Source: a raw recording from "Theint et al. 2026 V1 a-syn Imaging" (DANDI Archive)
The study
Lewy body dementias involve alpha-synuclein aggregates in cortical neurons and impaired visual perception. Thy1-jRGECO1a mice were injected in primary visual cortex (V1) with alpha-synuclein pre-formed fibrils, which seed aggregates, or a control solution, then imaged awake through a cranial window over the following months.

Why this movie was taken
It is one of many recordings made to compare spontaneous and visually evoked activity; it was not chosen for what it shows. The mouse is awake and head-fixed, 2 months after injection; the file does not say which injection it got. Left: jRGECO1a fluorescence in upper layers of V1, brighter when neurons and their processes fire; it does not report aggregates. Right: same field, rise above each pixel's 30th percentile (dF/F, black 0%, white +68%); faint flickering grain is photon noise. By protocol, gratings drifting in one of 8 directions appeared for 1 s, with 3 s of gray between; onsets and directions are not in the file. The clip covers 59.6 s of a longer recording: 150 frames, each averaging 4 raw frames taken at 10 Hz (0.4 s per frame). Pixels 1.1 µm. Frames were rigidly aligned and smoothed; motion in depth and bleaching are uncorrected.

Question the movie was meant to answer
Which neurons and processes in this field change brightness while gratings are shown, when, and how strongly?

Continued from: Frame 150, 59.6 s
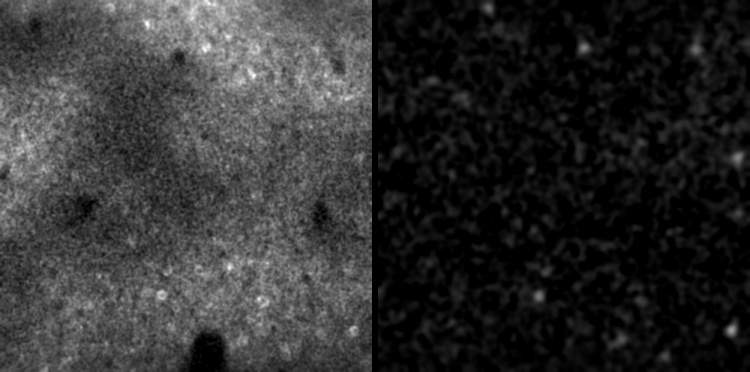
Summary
V1 alternates between shared bouts of activity and quiet. Pyramidal neurons spike, calcium enters and jRGECO1a brightens; pumps then clear the calcium and the signal falls, fast enough in Thy1 mice (half-decay 110-180 ms, PMC6181368) to vanish within one or two frames. The neuropil, the mesh of dendrites and axons, sums weak activity from many cells, while a few somata and processes stand out against it.

Neuropil rises peak near 0.0, 4.0, 8.8, 12.4, 16.4, 20.8, 25.2, 28.4, 32.0 (weak), 36.0, 40.0, 44.0, 48.0, 52.8 and 56.0 s. Troughs follow most of them, the deepest at 5.6, 22.0, 26.0, 30.0, 42.0, 45.6 and 57.6 s. Off-cycle activity starts at 19.2 s and surges at 53.6 to 54.0 s, when nearly 40 structures are bright, the most in the clip; it then lingers in the lower left. Single cells also fire between bouts, as at 10.8 and 34.0 s.

The tissue clearly shifts only at about 1.6-2.4 and 8.0-8.8 s. Elsewhere vessels and resting puncta hold their pattern, so the rises and falls are mostly calcium.

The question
The movie answers much of this, without stimulus times. The 4 s rhythm is the strongest in the field's brightness. It also appears in three other mice viewing gratings, but not in two later recordings of this mouse before a black screen. The bouts are therefore very probably grating-driven. A response starts near each multiple of 4 s, lasts about 1.2 s and is followed by a dip.

Neuropil swings from about 10% below to 13% above its resting level; the brightest structures exceed 60%. About 40 of 129 active spots follow the cycle. The clearest is at the top field edge, strong in most cycles. Others respond in few: one at the lower-left edge fires at 12.4, 28.0 and 44.4 s. The pattern of active cells resembles itself most at eight cycles (32 s) and less at four (16 s), as direction- and orientation-tuned cells would if the eight directions recur in a fixed order. The soma left of centre instead fires off-cycle at 19.2-20.4, 34.0 and 54.0-56.4 s. Nothing here reveals the injection or any effect of alpha-synuclein.

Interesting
1. The neuropil falls below its resting level about 2 s into most cycles. Inhibition after the grating may suppress firing, or dilating vessels may absorb light. I am confident of the dip, unsure of its cause. Imaging a calcium-insensitive second fluorophore with vessel diameters would separate these.

2. Near 48.0 s the neuropil rises with few standout cells. Local dendrites or incoming axons from labelled cells may be active while nearby somata stay mostly silent. Confidence is moderate, because weak somatic signals are hard to detect. Separate axonal and somatic labelling, with neuropil-corrected traces, would help.

3. The off-cycle events at 19.2-20.4 and 53.6-54.8 s share several cells beyond the two brightest. A recurring spontaneous or arousal-linked ensemble could explain this. Confidence is moderate, with only two examples. Running and pupil records, and longer recordings with stimulus times, would test it.

